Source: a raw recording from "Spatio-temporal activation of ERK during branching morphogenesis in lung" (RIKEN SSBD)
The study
The authors use an ERK FRET biosensor in embryonic mouse lung epithelium to follow ERK activity under mechanical deformation. The collection includes isolated buds compressed parallel or perpendicular to their long axis, planar cultures on a silicone membrane that were stretched or compressed, and one bud imaged for actin under FGF1 plus a MEK inhibitor.

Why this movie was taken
It is the compression case of the planar cultures, paired with a stretch movie. Dissociated E12.5 lung epithelial cells were grown 2 days on collagen-coated PDMS; other lung cell types may surround the cluster. Left: YFP emission of cytoplasmic hyBRET-ERK-NES, grey, nuclei unlabelled. Right: same field, YFP/CFP ratio, blue (1.09, low ERK activity) to red (1.94, high), brightness following fluorescence; colour in dim areas or debris is unreliable, and colours are not comparable between movies. Single two-photon plane, 0.392 µm/pixel, 15 frames about 3.1 min apart, 0 to 43.9 min; 3 closely spaced images were omitted. All frames are inferred to follow compression, probably starting 1-2 min after it; its amount and direction are unknown. Frames were refocused by hand and not registered, so jumps in outline or brightness may be focal changes. Ratio is smoothed, background subtracted.

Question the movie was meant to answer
Does ERK activity in the epithelial cells change over time after uniaxial compression, and if so, when and where?

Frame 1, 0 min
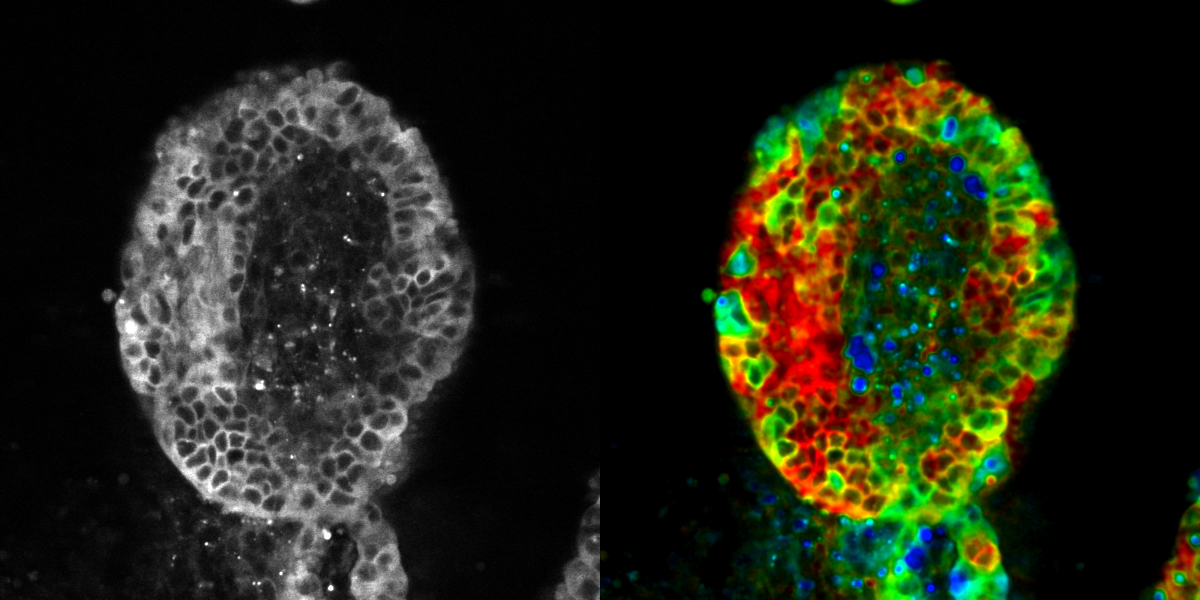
These embryonic lung epithelial cells have assembled after dissociation into an oval cluster on collagen-coated silicone. A rim of packed cells surrounds a dim interior, which may be a lumen or simply tissue outside this optical plane. On one flank the cells stand tall and narrow, roughly perpendicular to the outer edge, as in a columnar epithelium. At one end the cluster meets another epithelial structure, two walls around a dark gap, which I will call the neck.

In lung epithelium generally, FGF receptors drive ERK through Ras, Raf and MEK, while phosphatases turn it off, so activity reflects a running balance. When ERK phosphorylates the cytoplasmic hyBRET-ERK-NES sensor, FRET and the YFP/CFP ratio rise; dephosphorylation reverses this. The experiment asks whether shortening the substrate, and with it the attached cells, shifts that balance.

The cells have probably just been compressed, and their ERK activity is already uneven. It is high in a broad, contiguous domain along the flank opposite the columnar cells and continuing toward the neck, where the ratio reaches the top of the displayed range, so its peak may be underestimated. The tip and a dim group on the columnar flank's inner side are also high. It is low at the shoulder beside the tip, in isolated cells at the active flank's outer edge and near the neck. Adjacent cells can therefore hold very different ERK states, perhaps through differences in receptor input, local mechanics or cell type. The speckled interior is too dim to interpret. Without a pre-compression frame, this pattern could be pre-existing or an early response.

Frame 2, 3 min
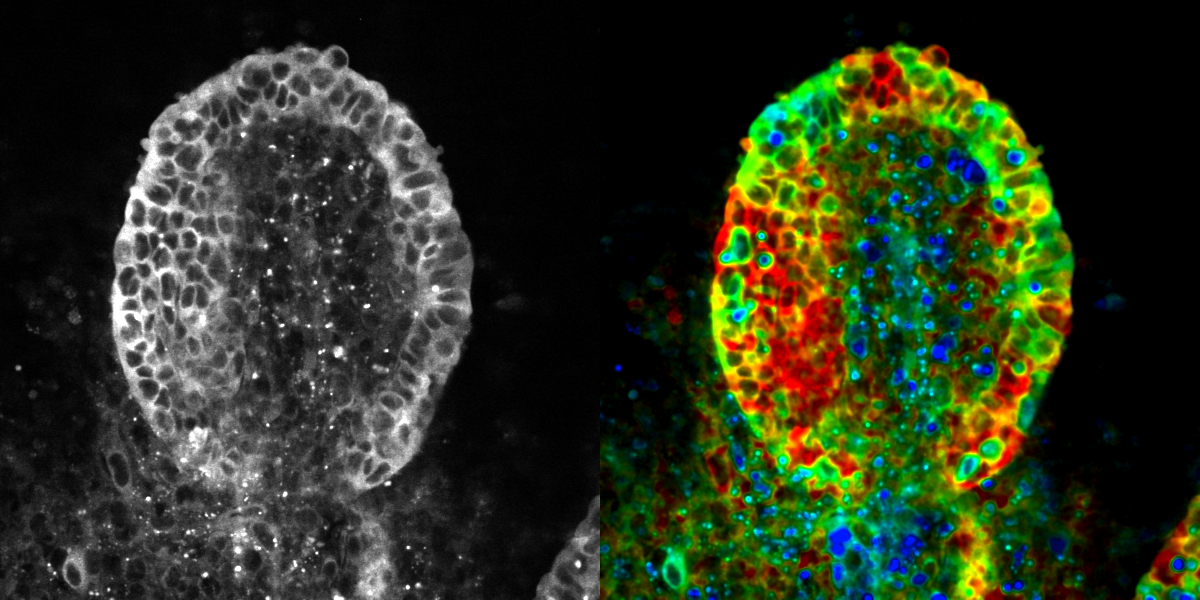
The epithelium keeps its main ERK pattern. The broad domain opposite the columnar flank still has a high ratio, with low-ERK cells persisting at its outer margin. Sustained Ras-Raf-MEK input balanced against phosphatases could hold these neighbours at different set points, and nothing here shows a uniform switch after compression.

A different level of the tissue is now in focus: the neck end that looked closed now opens into dim, speckled material, and nuclei stand out in the high-ERK flank. The ratio is lower at the shoulder beside the tip, while a small group of cells at the tip stays high, and it is higher along the columnar flank near the neck. ERK can change within minutes, but these may simply be different cells or depths, so I would not call either a response yet.

Weakly fluorescent cells, some elongated, now appear outside the cluster, perhaps mesenchymal. The interior merges with this material, making a sealed, empty lumen less likely at this level.

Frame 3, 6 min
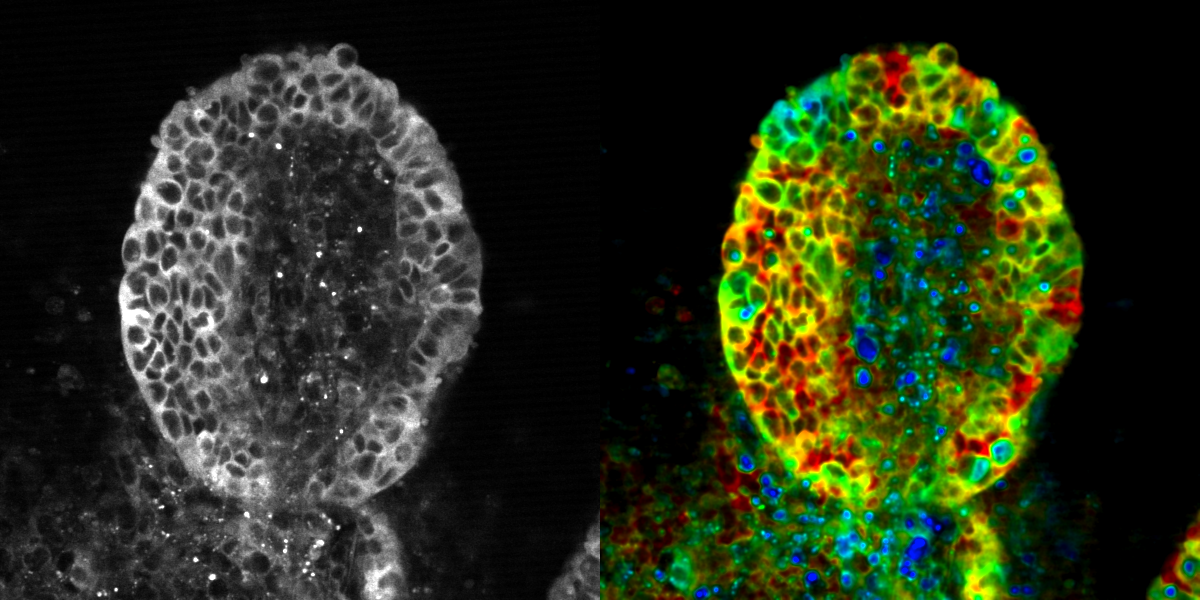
ERK activity appears to be falling in the flank that had been most active. The contiguous high-ratio domain has broken into scattered high-ERK cells and strips, with most neighbours now intermediate. If real, phosphatases are outpacing the kinases that phosphorylate the sensor, and minutes is long enough for that. In MDCK epithelium stretch raises ERK within 5 min, with EGFR phosphorylated earlier, and relaxing the fly notum transiently lowers it, yet squeezing bronchial epithelium from apex to base raises it [PMC10638131]. Compression could therefore act in either direction, and this movie does not show the mechanism.

Focus weakens that reading: the inner part of this flank, blurred before, now shows crisp nuclei, so different cells or depths are being compared. Cells midway across the flank that were already sharp also drop, which favours some true loss, although the outermost margin barely changes.

The response is not uniform. A low-ERK group at the shoulder and high-ERK cells at the tip keep their states, and the columnar flank does not fall, with a ratio if anything slightly higher than at 3 min. The loss is so far confined to one flank, suggesting that local set points persist.

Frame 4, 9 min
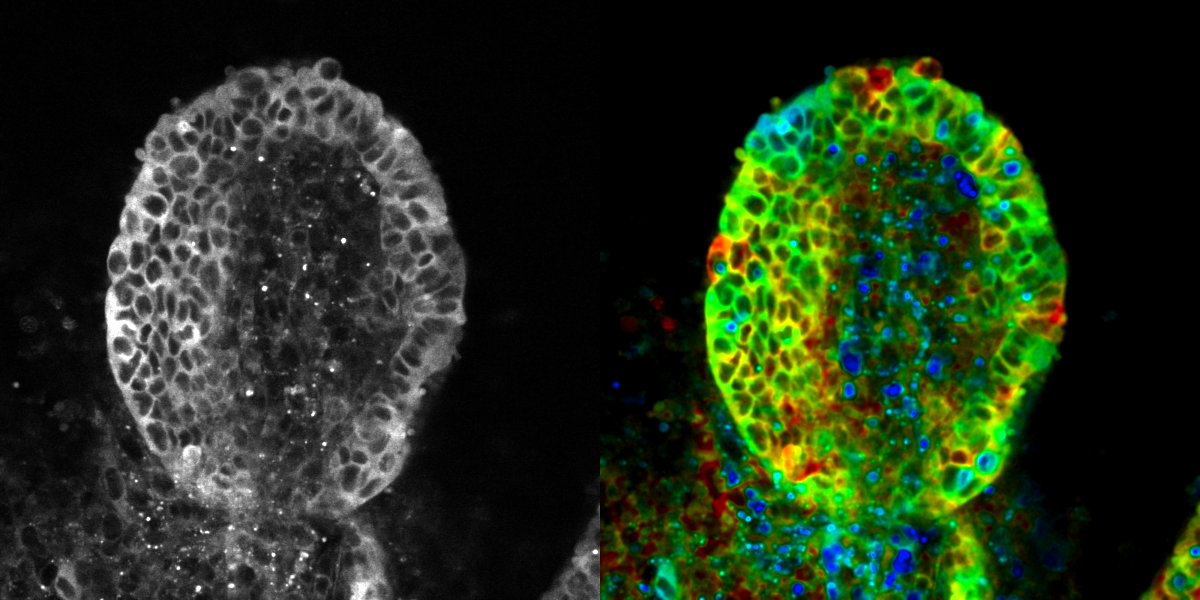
ERK activity is now falling through most of the epithelium, not just its formerly most active flank. Many cells there can be matched by their nuclei and neighbours, and their ratio has dropped from high to intermediate within about three minutes, so refocusing alone is a weaker explanation than before. The tip and columnar flank decline too, including most of the patches I described as holding their state at 6 min.

Such a broad, nearly synchronous drop suggests reduced input to the pathway shared across the tissue, with phosphatases then dephosphorylating the sensor. Relaxed tension in shortened cells, lowering receptor signalling, is one possible cause, but without an uncompressed control I cannot assign it to compression.

Cell-to-cell differences survive the decline: the shoulder group remains lowest, while a few cells at the tip and outer edges stay high. Those exceptions also argue against a purely uniform artefact such as YFP bleaching.

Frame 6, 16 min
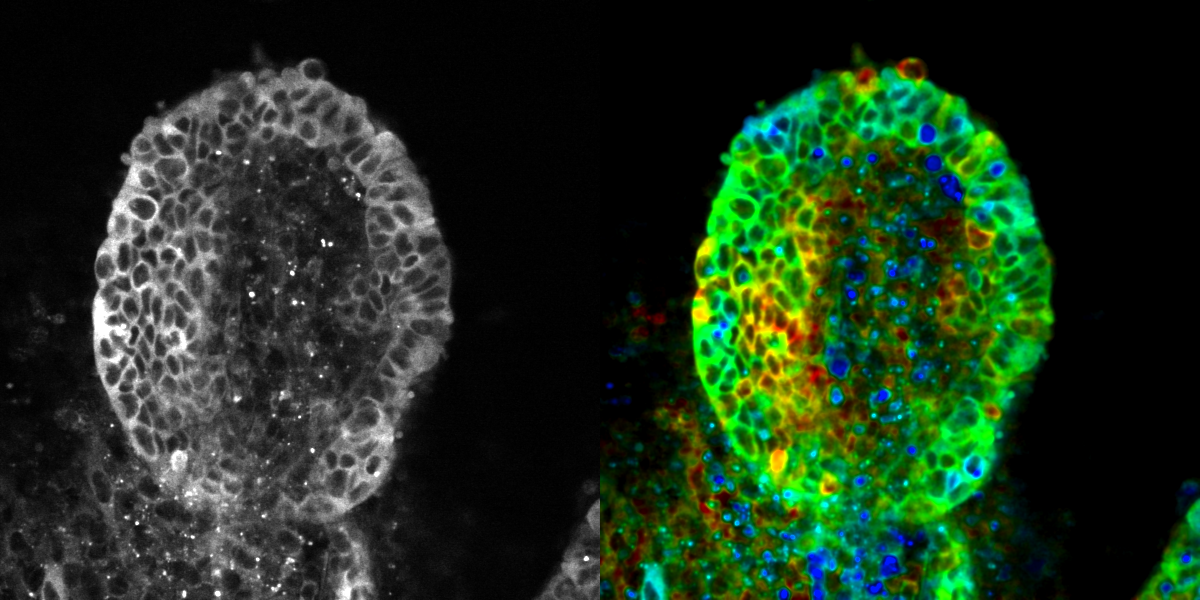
ERK activity is no longer falling everywhere; the epithelium is splitting into declining and recovering regions. Loss continues on the outer side of the columnar flank, around the tip and along most of the outer margin of the opposite flank. Most outer-edge cells that were high at 9 min are fading, in steps over two successive images, which suggests phosphatases still outpace MEK input there. One outer-edge cell of that flank does the opposite, going from intermediate to high by 13 min and staying there at 16 min.

On the inner side of the formerly most active flank, a contiguous patch stops falling by 13 min and edges up by 16 min, by about 0.03-0.04 in ratio, with some cells within it reaching high. A dim inner group on the columnar flank also rises. Many of these cells can be matched by their nuclei, so refocusing is unlikely to explain it fully, although the dim innermost borders remain unreliable.

This weakens my idea of reduced input shared across the tissue. Inner cells rising on both flanks while outer cells fall suggest a drive that depends on position, perhaps uneven strain or ligand passed between cells, as EGFR ligands do in MDCK epithelium [PMC8548211]; neither is tested here.

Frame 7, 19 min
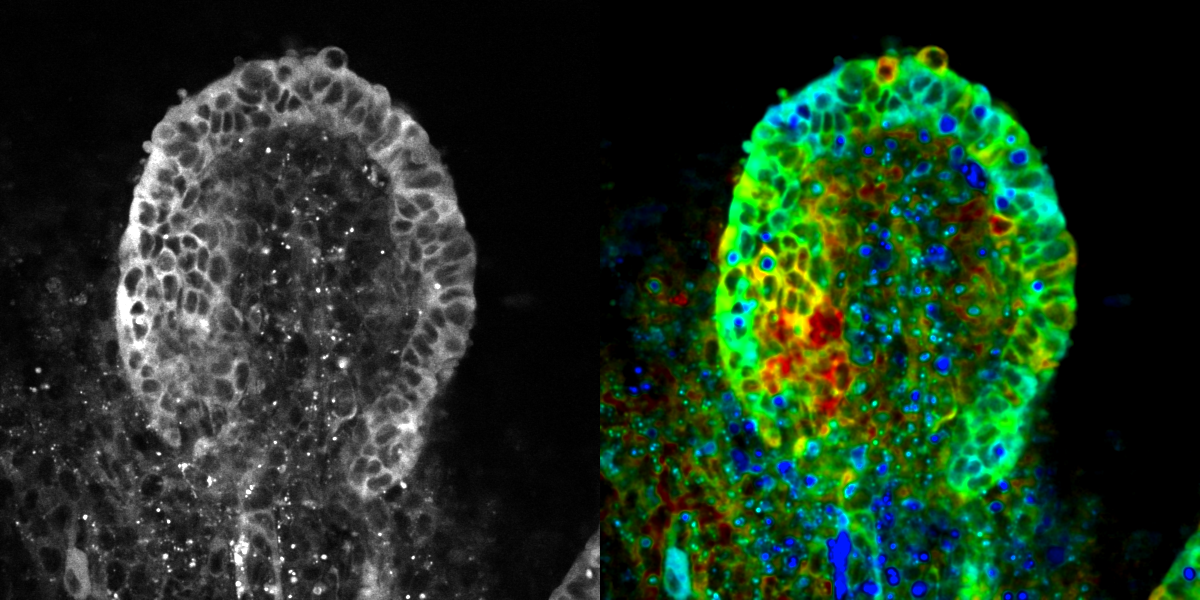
The split between declining and recovering regions has sharpened. ERK activity is lower around the tip and along the outer margin of the formerly most active flank, where many cells now have a low ratio, while the inner patch of that flank holds the highest ratio in the epithelium. MEK input and phosphatase activity are therefore probably balanced differently across only a few cell widths.

A different depth from 16 min is in focus, so the latest step is uncertain, but the plane roughly resembles that at 3 min. Against that image the ratio is lower in almost all of the epithelium, by about 0.13 on average, with the largest loss at the tip, about 0.28, and a large one on the columnar flank toward the tip. The overall fall therefore does not depend on refocusing alone. At this level the tip is only one or two cells thick and the neck end opens widely, so some of the earlier multilayered appearance probably came from cutting the wall obliquely.

Within the active patch, sharply resolved cells have a moderately high ratio, but the strongest signal lies in blurred tissue beside them. I trust that the patch persists more than that it intensified. The columnar flank is mostly low to intermediate at this level.

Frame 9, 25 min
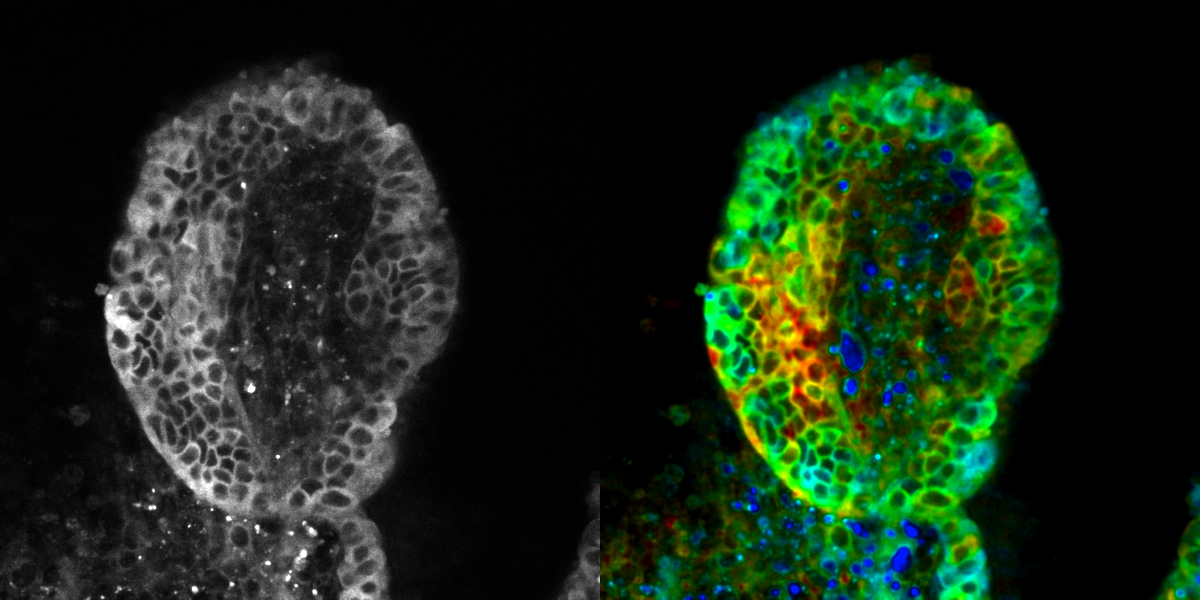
ERK activity holds steady from 19 to 22 min, when the plane stays the same: the inner patch of the formerly most active flank remains high, and its outer margin, the tip and most of the columnar flank remain low to intermediate. The fast decline therefore seems to have slowed, with kinase and phosphatase activity nearer balance.

By 25 min a different depth is in focus, where the epithelium closes at the neck, much as at 0 min. High ERK activity still forms a band on the inner side of that flank, now in sharply resolved cells, so the strong signal I distrusted at 19 min probably reflects real activity. At 0 min, high activity filled much of the flank and continued toward the neck. Compared with that image the ratio is lower in nearly every region, by about 0.16 on average and 0.3 at the tip, so a net loss across most of the tissue is likely, though depths match only roughly.

The polygonal inner group on the columnar flank, seen at 0 min, is back in view and still high, though below its starting level. It kept more activity than the tip, which suggests that inner cells hold a higher set point rather than that this group has recovered.

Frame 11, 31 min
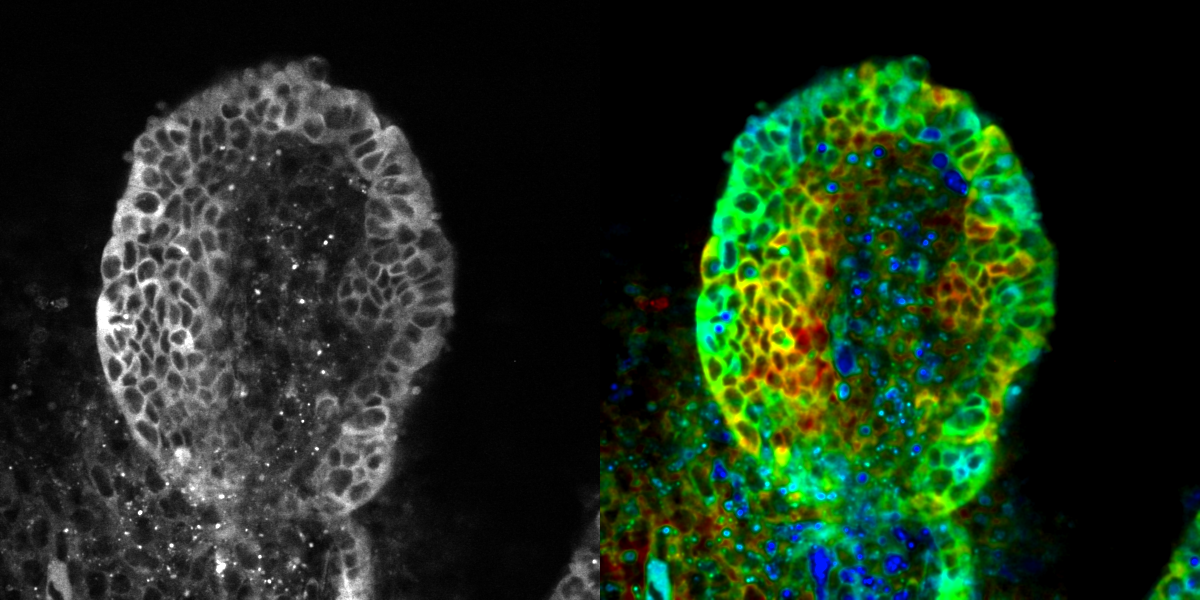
ERK activity keeps its inner-to-outer contrast, and the balance is now almost stationary. In the inner patch of the formerly most active flank, cells that can be matched stay moderately high to high from 25 to 31 min, with a change of only about 0.02 in ratio, and the highest values lie near the dim inner border. Cells along most of the outer margin remain low to intermediate. Refocusing opens the neck end and brings more of the patch into sharp view, so the slightly duller look of the strongest cells is no secure loss of activity.

On the columnar flank, the inner high-ERK cells persist in all three images, and more come into view as small polygons, probably cut end-on or obliquely where the wall slopes. A short strip of cells running outward from them is also moderately high at 28 and 31 min. Both flanks therefore now share an inner bias, perhaps reflecting ligand access, local strain or position within the epithelium. Stronger loss of CFP than YFP in deeper, dimmer tissue could exaggerate it. No new tissue-wide switch is visible, consistent with slow adjustment of kinase and phosphatase balance.

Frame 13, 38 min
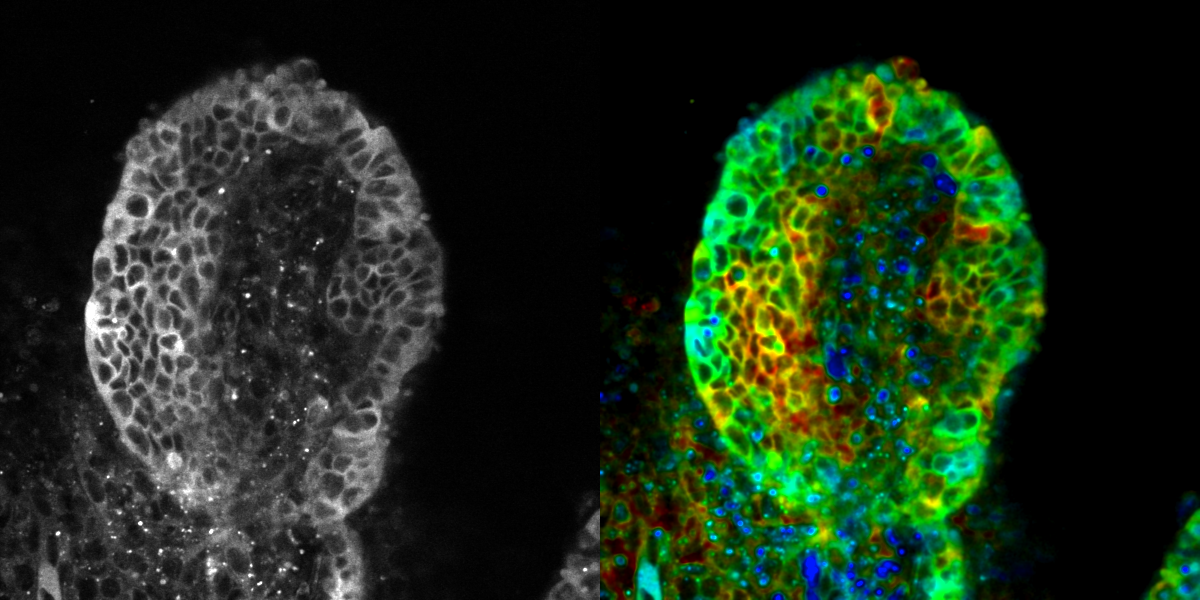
The epithelium keeps its inner-to-outer ERK contrast while small groups of cells change on their own. In the inner patch of the formerly most active flank, recognisable cells stay moderately high to high at both 34 and 38 min, with a few rising slightly toward its outer side. The low-to-intermediate outer margin beside them barely changes.

On the columnar flank, a short strip of cells running outward from the inner polygonal group goes from moderately high at 31 min to intermediate by 38 min, while the polygons themselves slip only slightly and a cell or small group just tipward stays high. A fall limited to one strip is hard to explain by bleaching, and probably reflects local differences in MEK input or phosphatase activity.

At the tip, a narrow cell goes from intermediate at 34 min to high at 38 min. Its nucleus can be recognised in both images and the surrounding cells match well, so this is probably a local activation within about 4 min, although a small change of focus at the tip's edge leaves some doubt. No tissue-wide return toward the initial pattern is visible.

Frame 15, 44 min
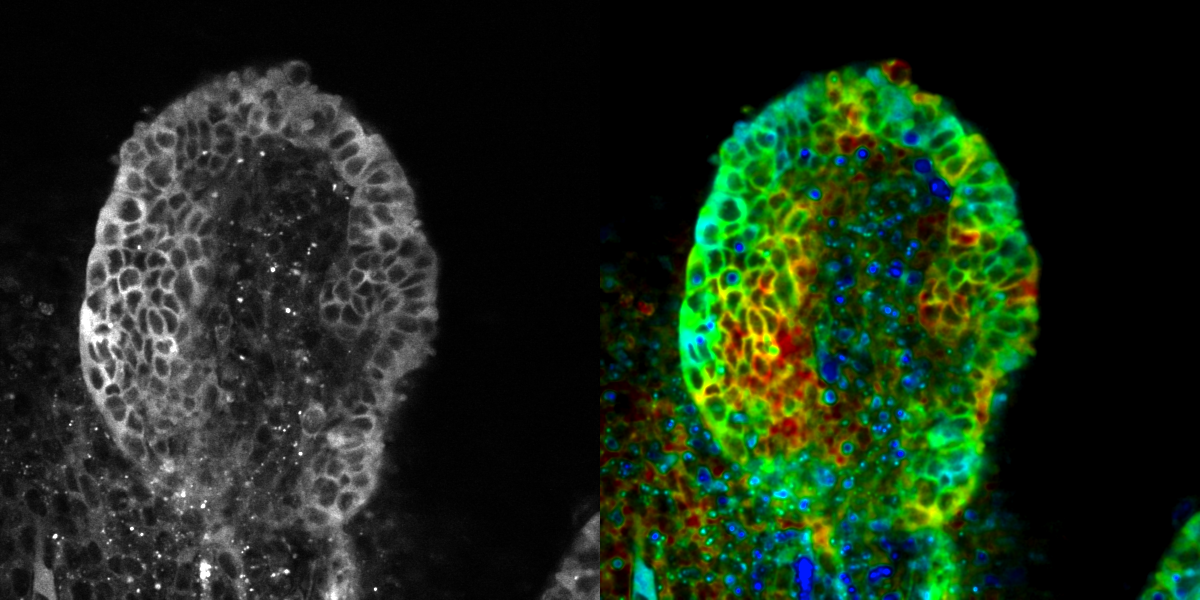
The epithelium ends the movie with its inner-to-outer ERK contrast intact, while activity shifts slightly within the inner patch of the formerly most active flank. Recognisable cells on its outer, tipward side slip a little by 41 min, so the small rises I noted at 38 min were brief. Toward the neck, the high ratio strengthens slightly over both images, but mostly in blurred tissue, so that gain is less secure.

Activity at the tip beside the narrow cell is still high at 41 min and weaker by 44 min, so that activation was short-lived. At the columnar flank's outer edge, a small group of cells rises a little at 41 min and then steeply to high at 44 min, a gain of about 0.26 in ratio within about 3 min. The same cells stay in focus, so this is a real local activation, among cells that had been low to intermediate. Single cells or small groups can thus still switch ERK on while the tissue average stays flat, as with the stochastic ERK pulses known in MDCK and NRK-52E cultures [PMC10638131]; what triggers it here is unknown.

Overall, ERK activity fell broadly over about the first 20 min, with inner cells steadying or edging up from 13-16 min, and the initial pattern never returned. This fits a transient response to compression settling into regional differences, but without a pre-compression or uncompressed control, the cause remains open.

